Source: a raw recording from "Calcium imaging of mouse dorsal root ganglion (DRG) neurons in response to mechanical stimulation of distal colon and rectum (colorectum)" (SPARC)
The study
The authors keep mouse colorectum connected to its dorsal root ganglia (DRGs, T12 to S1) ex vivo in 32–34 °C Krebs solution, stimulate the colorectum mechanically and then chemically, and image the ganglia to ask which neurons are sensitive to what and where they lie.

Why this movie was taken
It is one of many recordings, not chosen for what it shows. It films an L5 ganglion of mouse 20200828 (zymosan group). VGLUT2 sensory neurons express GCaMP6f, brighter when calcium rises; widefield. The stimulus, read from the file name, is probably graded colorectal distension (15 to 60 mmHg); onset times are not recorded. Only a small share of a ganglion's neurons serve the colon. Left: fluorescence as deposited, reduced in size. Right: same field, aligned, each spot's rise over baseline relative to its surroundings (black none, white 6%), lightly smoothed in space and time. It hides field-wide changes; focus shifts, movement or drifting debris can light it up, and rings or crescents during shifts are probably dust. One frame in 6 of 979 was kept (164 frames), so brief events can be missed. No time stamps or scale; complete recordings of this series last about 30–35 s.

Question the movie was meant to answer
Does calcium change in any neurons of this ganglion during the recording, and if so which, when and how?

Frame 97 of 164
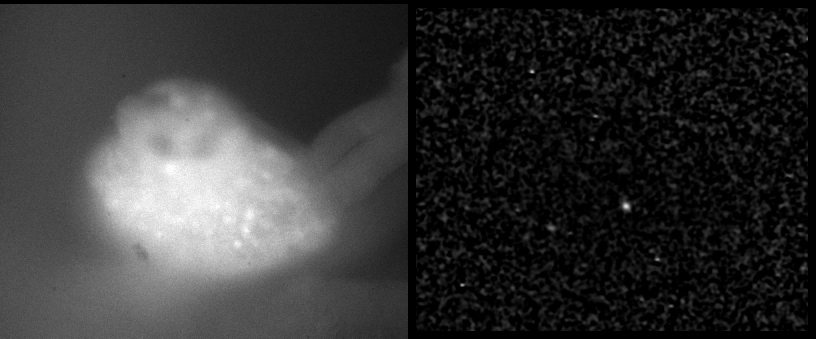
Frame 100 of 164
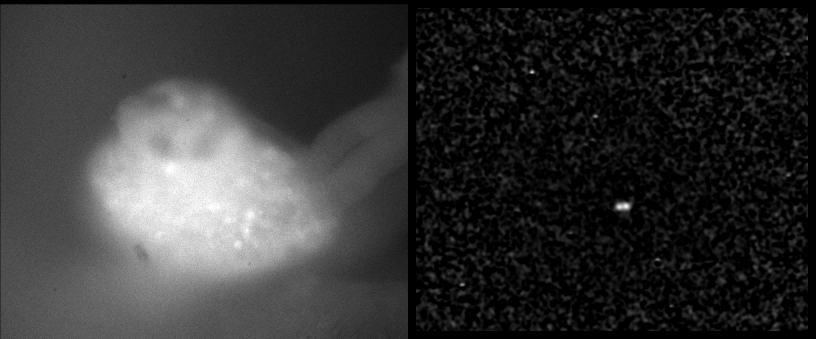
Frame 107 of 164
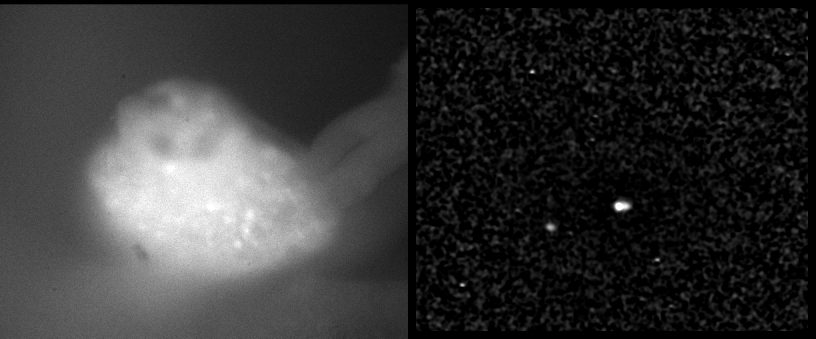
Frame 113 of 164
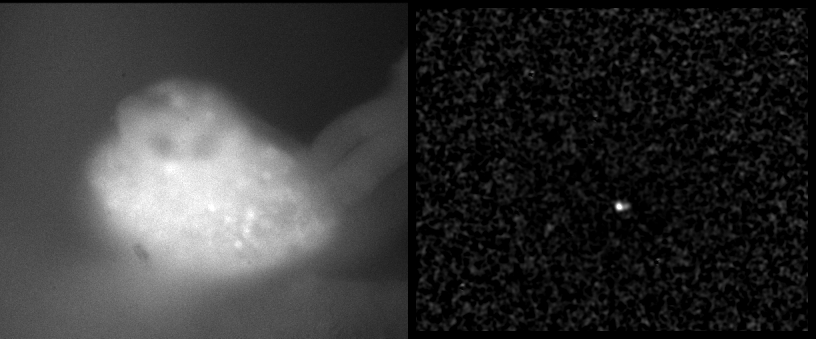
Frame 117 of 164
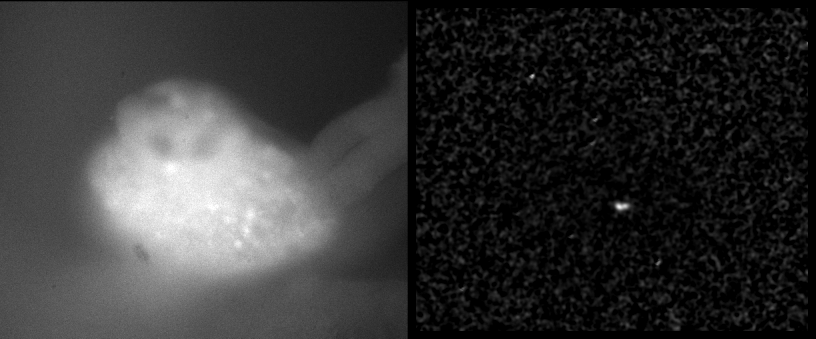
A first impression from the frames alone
Two neighbouring somata are recruited one after the other and hold calcium for seconds. Seen: one compact spot appears by frame 94 and is clear at 97-98. A second lobe joins it on the mid-ganglion side by frame 100 and becomes the stronger by 107-108. Both lobes are still present at 122-123. Earlier notes measured about 3-4% in raw fluorescence. Established: GCaMP6f rises when spikes admit calcium, and rises held for seconds need repeated spiking or slow clearance. Inference: two neurons fire for several seconds with staggered onsets. Afferents with different thresholds on a pressure ramp would fit, but so would local coupling or chance overlap of spontaneous bursts. They are the strongest rises in an otherwise quiet ganglion.

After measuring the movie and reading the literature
Two neighbouring sensory neurons fire one after another
In a mouse sensory ganglion still wired to the colon, two side-by-side nerve cells lit up about a second apart in one of eight recorded gut stretches, but neither answered the strongest stretch and one also fired alone twice, so they are not simply switching on in order of pressure and what drives them is unresolved.

What cannot be tested comes first: there is no pressure log, motility record or nerve block, so the cause of these signals is unproven. One staggered event was seen, in 1 of 2 recordings of this ganglion.

That event is real. Two sources 7.4 px apart fit far better than one. The right cell leaves baseline at frames 89-91, the left at 99; half-rises are near 94 and 100. Peaks of 8.7% and 8.5% (5-frame means) exceed the 4.2% maximum at 300 random tissue positions, and an injected left-only signal barely bleeds into the right trace. The order comes from unsmoothed source frames, so the processed panel did not create it. The cells adjoin in projection; they need not touch.

The first reader missed that the left cell is already bright at frame 1, fading with its neighbour dark, and that the right cell dips near 115 and rises again at 117-124. Part of the 'held' calcium is slow decay.

Dust on the optics supplies a clock. The deposited frames are tissue-aligned, so dust shows the movement removed: four bouts in each recording, which I infer are the paper's four 5-s pressure steps.

On that clock, left is active in 2 of 8 steps and once before any step; right in 1 of 8. At the strongest step, 0 of 4 tests respond. Stable thresholds on a ramp therefore fail. The main-movie traces do not lock to the steps (p=0.67 and 0.36), while 6 of 10 sites in an L6 recording do.

Several measurements go against calling the bouts ongoing. Left in the second recording tends to follow a step (p=0.05); 3 of 4 recorded onsets fall within steps; other sites brighten in the same steps. Two of the 6 locked L6 sites are also weakest at the top step, so missing it does not rule out gut drive. I have therefore lowered irregular or loosely driven bouts to about 50% and raised unreliable or contraction-driven gut afferents to about 38%.

Cross-excitation is unlikely (about 6%): left fires without right in 2 of 3 episodes, and right's second rise does not re-excite left.

The nearest opened paper found 7 of 791 colorectal afferents in L5, all in the class that responds at 30, 45 and 60 mmHg. Spontaneous bouts in inflammation and neighbour cross-excitation are known ideas. What remains new is one staggered pair, which the source text read does not mention. Full-rate traces, pressure and motility records, and lidocaine on the colonic nerves would decide.

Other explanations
1. Distension-sensitive but unreliable or fatiguing afferents, or afferents driven by colon contractions (about 38%, raised). For: the points listed above as against; and L6 shows that failing at the top step does not exclude distension drive: of 6 step-locked L6 sites, 2 (cells 1 and 3) are weakest at step 4, and 2 (cells 4 and 5) are weakest at step 3. Against: left is raised before step 1; 6 of 8 steps leave left silent and 7 of 8 leave right silent.
2. Stable thresholds on a pressure ramp, as first proposed (about 3%). The stimulus appears as steps, not a ramp; left starts 14 kept frames into step 3; 0 of 4 tests respond at the top step; left fires at a lower step in Lyr2 and before step 1.
3. Cross-excitation from right to left (about 6%). For: adjoining cells; left follows right once. Chance of two of three active sites lying within 8 px is about 0.02, rising to 0.09 for six sites and 0.24 for ten; post hoc, uniform mask. Against: left fires without right in 2 of 3 episodes; right's second rise does not re-excite left.
4. Artefact, or one cell seen as two (about 3%): see checks.

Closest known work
Nearest opened: PMC6513768 (passages). 791 colorectal afferents under stepped distension; only 7 (0.9%) in L5, all high-threshold muscular, a class defined as responding at 30, 45 and 60 mmHg. Same: stimulus, indicator, ganglion level. Differs: these two cells respond in single steps and not at the last. Left as new: only this one staggered pair.
PMC7991386 (opened): same system and step-related movement; no pair analysis in the parts read.
PMC11017743 (passages): spontaneous calcium transients in L4 DRG in inflammatory pain, silenced by lidocaine. Differs: paw, in vivo, GCaMP6s; no block here.
PMC4602093 (passages): review; colonic inflammation increases glial gap-junction coupling and neuron excitability. Differs: no timed imaging of pairs in the passages.
PMC4549732 (passages): states that neighbouring DRG neurons can cross-excite. Differs: nerve-entrapment model.
PMC3791392 (opening of abstract only): stretch-activated firing of mouse colonic afferent endings, not somata.

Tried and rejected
One fixed source; a third blob. Movement, focus or global brightness as cause. Unmixing bleed and random-site noise. Stable threshold order. Lyr1 and Lyr2 as simultaneous planes: rejected because dust positions match (same sensor) while step timing and the left cell's active step differ. My own earlier statement that L6 cells follow every step was too strong: 6 of 10 sites lock overall, several with weak steps. Failed: automatic onset count at site 3.
Could processing produce it? The right panel's smoothing, background subtraction and 6% ceiling cannot explain it, because the order was measured on the left panel with no temporal smoothing. Keeping 1 frame in 6 limits onset precision to about one kept frame, well below the 6-frame lag, but hides fast events. Widefield projection means the cells adjoin in projection; they may lie at different depths and need not touch. The authors' alignment was not checked independently. Lyr2 may be at another focus, so right's silence there is weak evidence.

